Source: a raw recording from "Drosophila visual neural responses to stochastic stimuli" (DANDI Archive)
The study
The authors altered ion channel expression in single cell types of the fly motion-detection circuit, to ask how the timing of excitatory and inhibitory inputs to the direction-selective T4 and T5 cells relates to the speed tuning of motion detection.

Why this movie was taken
It is one of many recordings of neural responses to visual stimuli, here from a control female fly with no manipulation listed (Mi1_GC6f); other files come from flies with potassium channel manipulations in Mi1. Mi1 neurons, excitatory medulla inputs to T4, are imaged by two-photon microscopy (930 nm) in the optic lobe of a living fly. They carry GCaMP6f, brighter when calcium rises. One grey fluorescence panel, 195 frames, 0 to 59.69 s, about 0.31 s apart; each averages 4 raw frames. Times assume 13 Hz; the series header says 3 Hz, taken to be an error. The clip is an excerpt (raw frames 2173-2952 of 11576), with fixed contrast, smoothed and enlarged 2x. Frames appear already motion-corrected, so black margins and jumps may occur; bleaching is uncorrected. Uniform flicker or horizontal stripes are probably stray stimulus light. Scale, orientation and the stimulus shown during the clip are unknown. Nobody chose it for its content; it may be uneventful.

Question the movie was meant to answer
How does calcium in control Mi1 neurons vary over time and place during a visual stimulus session?

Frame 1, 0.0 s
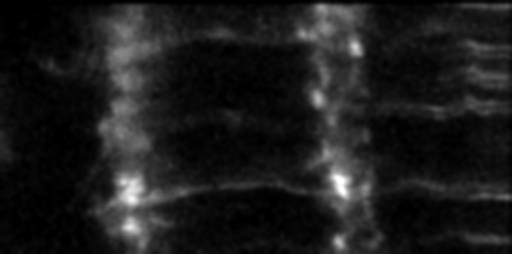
These are Mi1 neurons of the fly medulla, roughly one per visual column, so neighbouring cells report neighbouring points of visual space. From other work, Mi1 receives photoreceptor signals mainly through lamina neurons such as L1, depolarises to brightening (ON), and carries graded signals to arbors in layers M1, M5 and M9/10, where it excites T4 dendrites. T4 compares this input with differently timed excitation and inhibition to compute motion direction, so Mi1's kinetics matter for speed tuning. This control recording gives the calcium dynamics of unmanipulated Mi1 cells, against which potassium channel manipulations can be compared.

The frame shows two layers of arbors joined by thin, parallel neurites, the long axes of individual columns. Neurites continue beyond the layer inside the close-up, so it is probably M5, with the other layer either M1 or M9/10; the unknown orientation leaves this open.

GCaMP6f signal is uneven. One column is bright in both layers and along the connecting neurite, while most neighbours are dim, with scattered bright varicosities. The matching brightness suggests a single cell labelled along its length, but one frame cannot separate raised calcium from stronger GCaMP6f expression or better focus. Changes over time will have to distinguish them.

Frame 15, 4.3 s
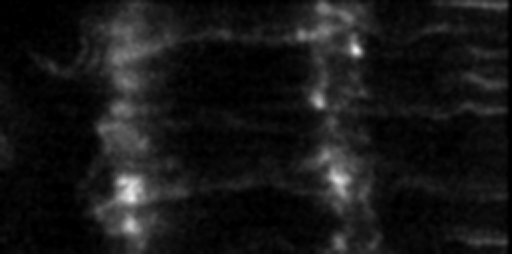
The Mi1 columns lose signal together here, as expected if a shared drive ends and calcium is cleared from many cells at once. After a brief peak at 0.3 s, arbors and neurites of several columns stay bright until about 2.8 s, then fall by about a third by 4.3 s. The bright column's second-layer terminal and its neurites fall with them, while its first-layer arbor dims only slightly. ON drive opens calcium channels in Mi1, so fading light or contrast would close them across columns.

The edges of the motion-corrected image also shift, so a small change of focus may be mixed in. But the fall is shared by columns and both layers, whereas a curved process outside the first layer keeps about the same brightness. A focus change strong enough to erase the neurites should probably have altered that process too. The persistently bright first-layer arbor fits strong GCaMP6f expression or high resting calcium.

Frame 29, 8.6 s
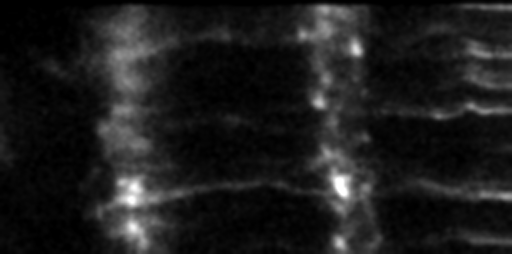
The Mi1 columns switch from a shared low to a shared high, most likely because a common drive depolarises them and opens voltage-gated calcium channels. Signal keeps falling until about 5.2 s and stays low, with small fluctuations, until 8.3 s. Between 8.3 and 8.6 s it rises about 1.6-fold in columns across the field, not only in the bright one. That column's terminal, connecting neurite and continuation brighten in the same step, and first-layer arbors rise by about a fifth to a third.

A rise completed within 0.3 s in both layers fits a GCaMP6f response to stimulus onset. Neurites look sharper at the same moment, but brighter thin processes stand out more without any change of focus, and the curved process outside the first layer does not weaken. Brain movement may add to the change in single structures; it does not readily explain a simultaneous gain in distant columns.

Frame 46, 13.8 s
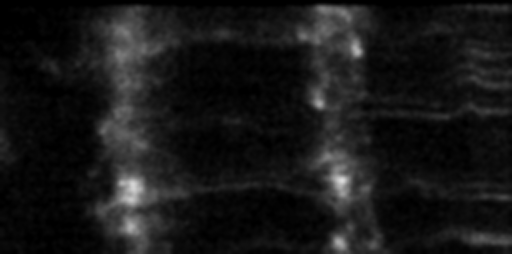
The Mi1 columns hold raised calcium for about 4.5 s and then fall together, which looks like a sustained visual response. Signal peaks at 8.9 s, sags until about 10 s, and stays high until 12.9 s in the bright column and its neighbours. In another study, Mi1 cells carrying GCaMP6f answered a 5 s full-field flash with a transient peak, then a sustained plateau that ended at light offset (PMC13211874). The lack of prompt decay is therefore no evidence against calcium: while depolarisation lasts, channels stay open and GCaMP6f stays bright.

Between 12.9 and 13.8 s arbors and neurites of most columns lose about a third of their signal, as expected when drive ends; the stimulus itself is not recorded. A neurite near the tissue edge does not follow, so it may belong to an unresponsive process or lie at a changing depth. Several neurites beyond the second layer look paired, probably from averaging displaced frames.

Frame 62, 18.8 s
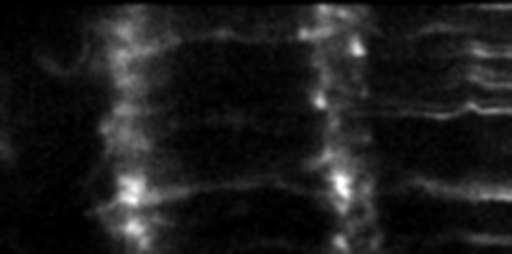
The Mi1 columns stay low for about four seconds and then rise together again, best explained by a second bout of shared drive. From about 14 to 17.8 s signal is low in both layers, and the bright column's connecting neurite and continuation are faint. From 18.2 to 18.8 s arbors and neurites of most columns brighten, and mean signal nearly doubles over about a second. The bright column's terminal makes its largest step at 18.8 s, and its first-layer arbor rises by about a third from its low point.

This rise comes about ten seconds after the one at 8.6 s and again recruits separated columns. It is slower, building over three or four time points, so calcium may enter more gradually or onset may be blurred by movement. The curved process outside the first layer stays visible throughout, neither vanishing nor trading places with the neurites, which makes refocusing a weaker explanation.

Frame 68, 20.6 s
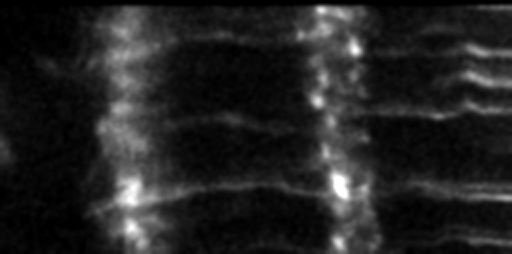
Calcium appears to keep building across the Mi1 columns, as expected if they remain depolarised. Mean signal of the other columns climbs by about a third between 18.8 and 20.6 s, first-layer arbors rise by about a quarter, and the bright column's terminal stays near the top of the display range. Its neurites on both sides of the second layer brighten too. Ongoing drive that lets calcium and GCaMP6f accumulate would do this; near-saturated display hides part of the terminal's change and makes it look more compact.

A middle column's connecting neurite emerges and second-layer varicosities stand out as separate beads, consistent with brighter cells. Beyond that layer, one neurite alternates between paired and single within a few tenths of a second, which supports averaging of displaced frames over a structural change. The bright column's continuation shows two lines at 20.6 s while its neighbours look single, so two neurites side by side remain possible there.

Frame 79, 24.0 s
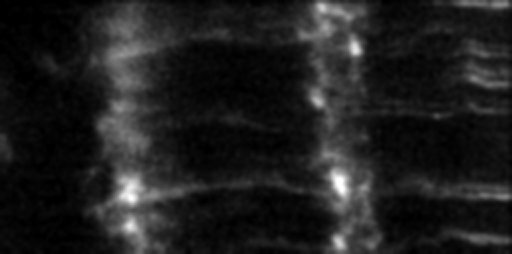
The Mi1 columns hold high calcium for most of this interval and start to decline together at its end. Signal stays on a plateau until about 23.4 s, then drops by about a fifth by 24.0 s in arbors of both layers and in neurites of several columns. The high state has lasted about five seconds since 18.8 s, similar to the one after 8.6 s. Drive of fixed duration that keeps Mi1 depolarised, then stops, would produce this.

The bright column's terminal and first-layer arbor follow the same course, so its greater brightness need not mean that its activity differs; stronger GCaMP6f expression would suffice. Its connecting neurite blurs for one moment at 21.2 s and recovers, too brief and too tied to loss of detail to read as activity. Neurites beyond the second layer also look paired at 24.0 s, as expected from averaging displaced frames.

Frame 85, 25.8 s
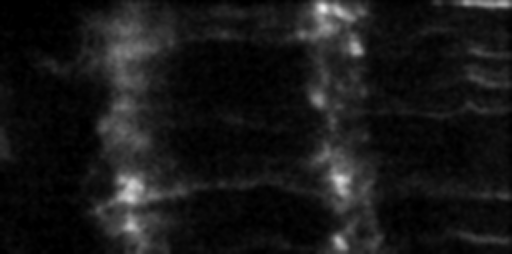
Calcium probably keeps falling across the Mi1 columns as their drive ends. From 24.0 to 25.8 s arbors in both layers and the neurites of most columns lose roughly a fifth to a third of their signal in the same smooth decline. The bright column's second-layer terminal falls by about a third, and its first-layer arbor dims too, by about a fifth. As Mi1 repolarises, its calcium channels close and pumps clear calcium, so GCaMP6f fades over one to two seconds; the slow slope may also mean that drive tapers off.

The compartments lose different fractions. Thin neurites fade most and the bright first-layer arbor least, which could reflect local calcium handling, constant background or near-saturated display. The terminal also changes outline and the continuation beyond the layer nearly disappears, so a little movement may contribute, but it need not be the main cause of a fall shared this widely.

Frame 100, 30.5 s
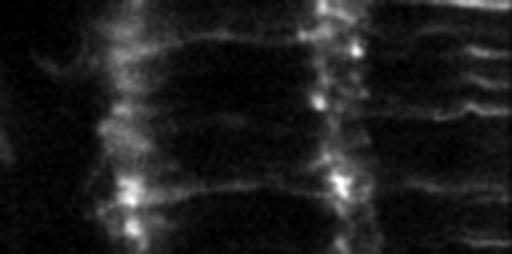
The Mi1 columns pass through another shared low and rise again, this time weakly, probably in response to renewed drive. Signal is lowest around 26.5 s, creeps up from about 27 s, and steps up at 28.6 to 28.9 s in arbors of both layers and in several neurites. The bright column's terminal brightens in the same step and strengthens further at 29.2 s. By 30.5 s the columns hold about a quarter to a half more signal than before the step.

Shared rises have now begun near 8.6, 18.7 and 28.7 s, close to ten seconds apart, each after several seconds of low signal. A repeating visual stimulus that depolarises Mi1 cells across the field explains this best, although stimulus timing is unknown. The smaller size of this rise could reflect adaptation, a change in the fly's state or slight loss of focus; the frames cannot separate these.

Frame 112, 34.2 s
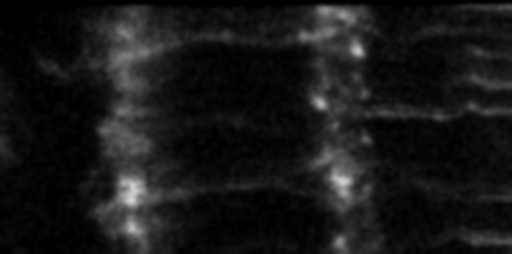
Most Mi1 columns hold their raised calcium until about 33.5 s and then begin to fall, again some five seconds after the rise, as expected if drive ends. The bright column departs from this pattern: its second-layer terminal sinks slowly from 30.8 s and is dim by 34.2 s, while its first-layer arbor changes little before the final fall. A small loss of focus or a locally waning response could explain this.

A middle column moves the other way for a short time. Its neurite beyond the second layer strengthens between 32.6 and 33.5 s, and a varicosity near its entry point roughly doubles by 33.8 s before dimming at 34.2 s. That one-second course would suit a local calcium transient in one column, but a bead passing through the focal plane would look the same. The neurite was already present farther out, so it has not grown, and its switching between paired and single lines fits averaging of displaced frames.

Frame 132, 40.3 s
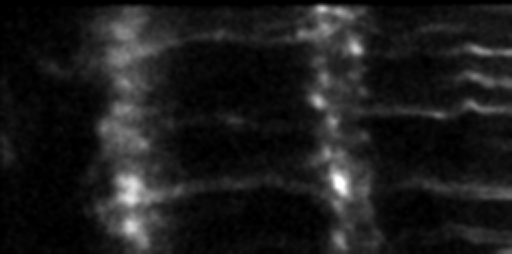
The Mi1 columns go through a shared low and then enter a fourth high phase, most likely as drive returns. Signal is low in both layers from 34.5 to 36.9 s. A small rise at 37.2 to 37.8 s, seen in the bright column's terminal and more strongly in several neurites, fades by 38.2 s; it could be a brief calcium response or a moment of better focus. From 38.8 to 39.1 s arbors and neurites of many columns then step up together and keep climbing to 40.3 s.

This onset again falls about ten seconds after the previous one. The bright column's terminal lags, fluctuating until 39.7 s and becoming compact and very bright only at 40.3 s, so its timing alone would make the cycle look irregular. Its first-layer arbor rises modestly too. The lag could be real, since each Mi1 cell sees its own patch of space, or come from residual movement.

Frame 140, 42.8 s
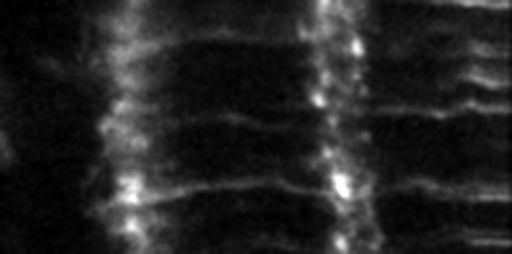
Calcium apparently continues to build in the Mi1 columns, as it did after 18.8 s. Over 2.5 s the mean signal of the other columns rises by about a fifth, first-layer arbors brighten by a similar amount, and the bright column's terminal stays very bright, with near-saturated display hiding part of its gain. Sustained drive explains this plateau well: while Mi1 stays depolarised, calcium entry continues and GCaMP6f need not decay.

By 42.8 s the bright column's connecting neurite is clearer along its length, a process beside the terminal is more distinct, and a middle column's thin connecting neurite can be traced. Brighter cells make such thin processes easier to see, without requiring sharper focus. A neurite of another column beyond the second layer peaks at 42.2 s and then weakens, so columns are not identical. The middle column's neurite there switches between single and paired within a few tenths of a second, consistent with averaging displaced frames.

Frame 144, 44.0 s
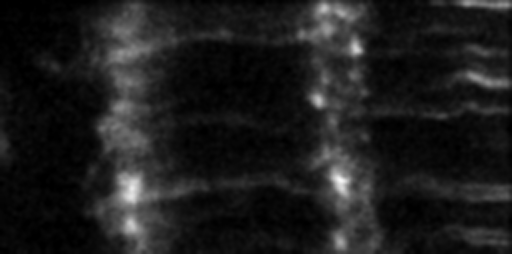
The Mi1 columns begin to lose signal together, as expected when depolarisation ends and calcium channels close. Mean signal of the other columns drops by about a quarter from 42.8 to 44.0 s, mostly after 43.4 s. First-layer arbors fall by about a fifth, and the bright column's terminal falls by about the same by 44.0 s, with its neurites on both sides of the second layer. Its first-layer arbor dims by a tenth or slightly more. The high phase that began near 38.8 s has again lasted about five seconds.

Columns are broadly synchronised, with exceptions: one neurite beyond the second layer is briefly brighter at 44.0 s, while its neighbours fade. That difference could come from movement or from a different patch of visual space. The terminal's sharp loss of outline at the last step may include some blur, but a fall spread over both layers and several columns points to a calcium decline.

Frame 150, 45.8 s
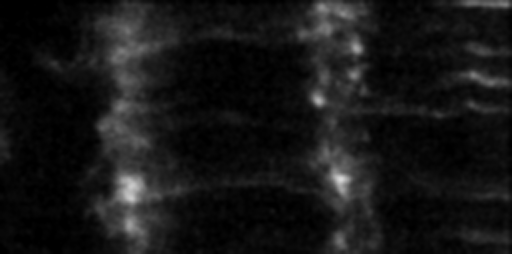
The Mi1 cells continue a smooth shared decline, consistent with calcium being cleared after their drive ends. From 44.0 to 45.8 s the mean signal of the other columns falls by about a quarter, first-layer arbors by about a fifth, and the bright column's terminal by about a fifth. Its continuation beyond the layer fades to a trace and its connecting neurite thins. Half of the total fall is over within about a second of its start at 43.4 s, a plausible pace for calcium extrusion and GCaMP6f unbinding.

The bright first-layer arbor falls too, but by a smaller fraction, so it remains the steadiest part of this column; strong expression with near-saturated display could flatten its changes. The curved process outside the first layer keeps about the same contrast while the neurites weaken, which argues against the tissue simply slipping out of focus.

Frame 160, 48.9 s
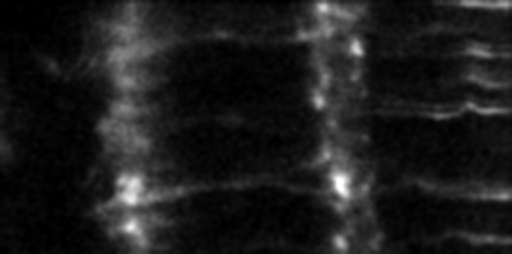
The Mi1 columns stay low and then rise abruptly together, most likely as a shared drive depolarises them again. From about 46.5 to 48.3 s signal is low and nearly flat in both layers. By 48.9 s, within 0.6 s, the mean of the other columns rises about 1.7-fold. The bright column's terminal brightens by about half, its neurites return, and first-layer arbors, including its own, gain roughly a quarter to a half. The curved process outside the first layer hardly changes.

Measured across the columns, shared onsets fall near 8.6, 18.7, 28.7, 38.9 and 48.7 s, about 10.1 s apart with little variation. Such regularity in widely spaced cells favours a repeating visual stimulus acting through lamina inputs on Mi1. Movement evoked by the same stimulus could add to the change. The middle column's neurite beyond the second layer appears as two unequal lines, probably from averaging displaced frames.

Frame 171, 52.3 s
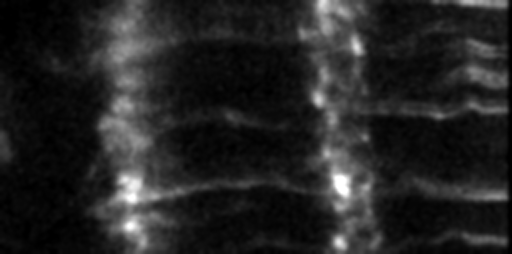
The Mi1 columns hold and slightly increase their raised calcium, as expected while a visual drive lasts. Mean signal of the other columns rises further from 48.9 s, peaking at 52.3 s, and first-layer arbors follow. The bright column's terminal stays compact and very bright for the whole 3.4 s. A single GCaMP6f transient would have faded, so continued depolarisation with open calcium channels is the likelier state; near-saturated display hides modest changes at the terminal.

A middle column's connecting neurite, barely visible at 49.5 s, emerges by 50.5 s and persists. It brightens as the other columns do, so rising calcium can account for its appearance, with a small shift of the tissue perhaps helping, since the image edges move from 50.2 s. The lines beyond the second layer blur at 50.2 s, look single by 51.1 s and separate again by 52.3 s, which favours averaging of displaced frames over two adjacent neurites, without excluding them.

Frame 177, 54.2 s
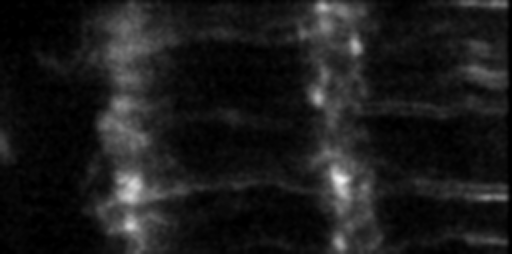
The Mi1 columns begin another shared decline, best read as calcium falling when drive ends. The bright column's terminal stays very bright until about 53.2 s, then loses about a fifth of its signal by 54.2 s. In the same second the other columns' arbors and neurites fall by about a quarter, and the bright first-layer arbor drops too. The high phase since 48.7 s has lasted nearly five seconds, as before. Loss of ON drive would repolarise Mi1 cells in every column, closing their calcium channels together.

Movement adds detail to this. The middle column's neurite beyond the second layer splits into two faint lines at 54.2 s as the bright column's continuation pairs, probably because displaced frames were averaged, which spreads the light and lowers its peak. But averaging conserves total light, and the summed signal falls in both layers, so blur cannot be the main cause.

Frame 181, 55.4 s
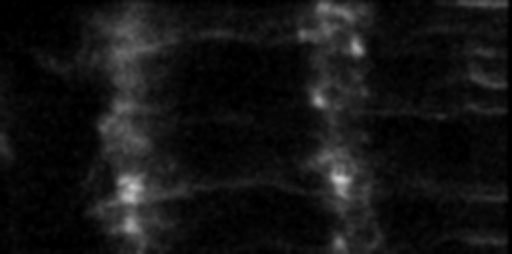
Calcium keeps falling in all Mi1 columns as the cells return to rest. Between 54.2 and 55.4 s the bright column's terminal loses about a quarter of its signal, its first-layer arbor about a sixth, and other first-layer arbors about a quarter. Neurites beyond the second layer lose a third or more, and the bright column's continuation almost disappears. This shared loss in both layers fits the end of a visual drive, with calcium pumped out and GCaMP6f unbinding.

Another column's connecting neurite stays traceable where it enters the first layer, but its signal also falls slightly, so it does not oppose the rest. Compartments differ in how far they drop; thin neurites show the largest fractional change, perhaps because arbors include more constant background. Beyond the second layer, the middle column's paired lines become one within 0.3 s and stay single, again favouring averaging of displaced frames over two adjacent neurites.

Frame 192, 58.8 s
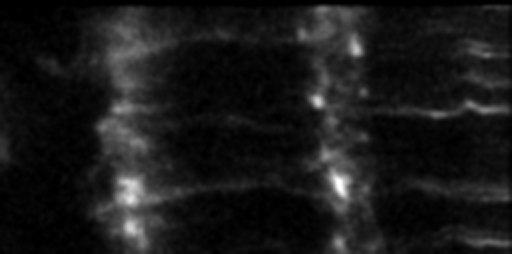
The Mi1 columns rise together for the sixth time, most likely because a repeating stimulus depolarises them and calcium channels open. Signal stays low from about 55.4 to 57.8 s, with the bright column's terminal dimmest at 57.5 s, and recovers slightly at 58.2 s. At 58.8 s it steps up in both layers: the terminal gains about a third, its first-layer arbor about a fifth, and the middle column's neurite beyond the second layer about doubles.

The image edge has shifted since about 57 s, so movement may change single structures. But edge position shows no consistent relation to brightness across the clip, and the shared onsets fall near 8.6, 18.7, 28.7, 38.9, 48.7 and 58.7 s, about 10.1 s apart. A cycle this regular, high for five seconds and low for five, is what 5 s light and dark periods would give. The actual stimulus is not recorded, so this remains an inference.

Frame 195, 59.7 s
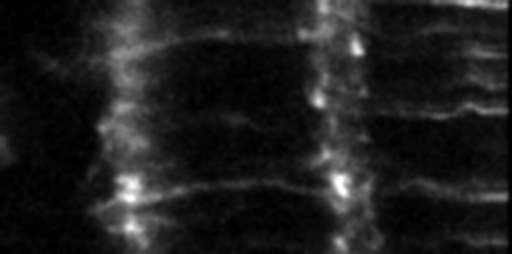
The Mi1 columns keep raised calcium and continue to climb slightly, as at the start of earlier high phases, so their drive probably persists. Over 0.9 s the mean of the other columns rises by about a sixth, first-layer arbors brighten by about a fifth, and the bright column's terminal and first-layer arbor both strengthen. Its connecting neurite is clear along its length by 59.7 s. Too little time remains to see whether the phase would last five seconds.

The middle column's neurite beyond the second layer broadens at 59.4 s and then narrows, but its total signal stays level, so this is probably displacement within the averaged frames. A neurite near the edge fades and another enters view as the image edges shift, which shows that some movement remains.

Across the clip, Mi1 calcium probably rises and falls about every ten seconds in columns across the field, with small movements adding local differences.

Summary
Mi1 neurons, about one per medulla column, carry graded ON signals to T4, and calcium entering as they depolarise brightens GCaMP6f. Two arbor layers and their connecting neurites are visible. The second is probably M5; a curved process leaving the first layer away from it could be a cell-body fibre, which would make the first layer M1.

Columns across the field brighten and dim together in both layers. Shared rises begin near 8.6, 18.7, 28.7, 38.9, 48.7 and 58.7 s, often within 0.3 to 0.6 s. Signal then stays high for about five seconds and falls over one to two seconds to a low that lasts until the next rise. The brightest column follows this cycle, although its second-layer terminal lags at 40.3 s. A repeating visual stimulus that depolarises many Mi1 cells is the best explanation, but it is inferred from the rhythm. Small movements add brief blur, paired lines and local differences.

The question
Largely, for time; partly, for place. In time, calcium apparently cycles every 10.1 s with equal high and low phases, and one shared pattern accounts for about 70% of the variation. Another study saw Mi1 GCaMP6f rise, hold a plateau and return to baseline with 5 s full-field flashes (PMC13211874), so the sustained phases here need no refocusing. The cycle does not track sideways brain displacement, and the curved process outside the first layer barely follows it. Another recording of this fly, and one from a different fly with an altered potassium channel, cycle at close to the same period, although not every recording does.

In place, thin neurites roughly double in the stronger cycles and other arbors gain about a fifth to four fifths, while the brightest first-layer arbor varies least. One middle-column varicosity brightens alone for about a second near 33.8 s, and an edge neurite does not follow the cycle. Axial movement cannot be excluded as a contributor. Unknown stimulus, assumed frame rate, near-saturated display and 0.3 s averaging prevent firm Mi1 kinetics.

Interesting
First, the regular ten-second cycle across columns suggests alternating five-second stimulus periods. I am confident in the shared cycle and fairly confident in a stimulus cause. Aligning raw frames to stimulus times and adding a calcium-insensitive red marker would test it and measure any movement.

Second, the cycles differ: one peaks at once and sags (8.9 s), others climb for seconds (18.8 to 20.6, 40.3 to 42.8 s), and the rise near 28.7 s is weakest. Adaptation, the fly's state, differing stimuli or slow focus drift could cause this, at low confidence. Repeated identical trials with behaviour recorded would separate them.

Third, one Mi1 column outshines the rest, yet its second-layer terminal changes by about the same fraction as the other second-layer arbors (roughly half). Strong GCaMP6f expression therefore seems likelier than unusual activity, with moderate confidence. A co-expressed red reference and volumetric imaging would test this, and could also show whether the paired neurites, probably averaged displaced frames, are ever two processes.

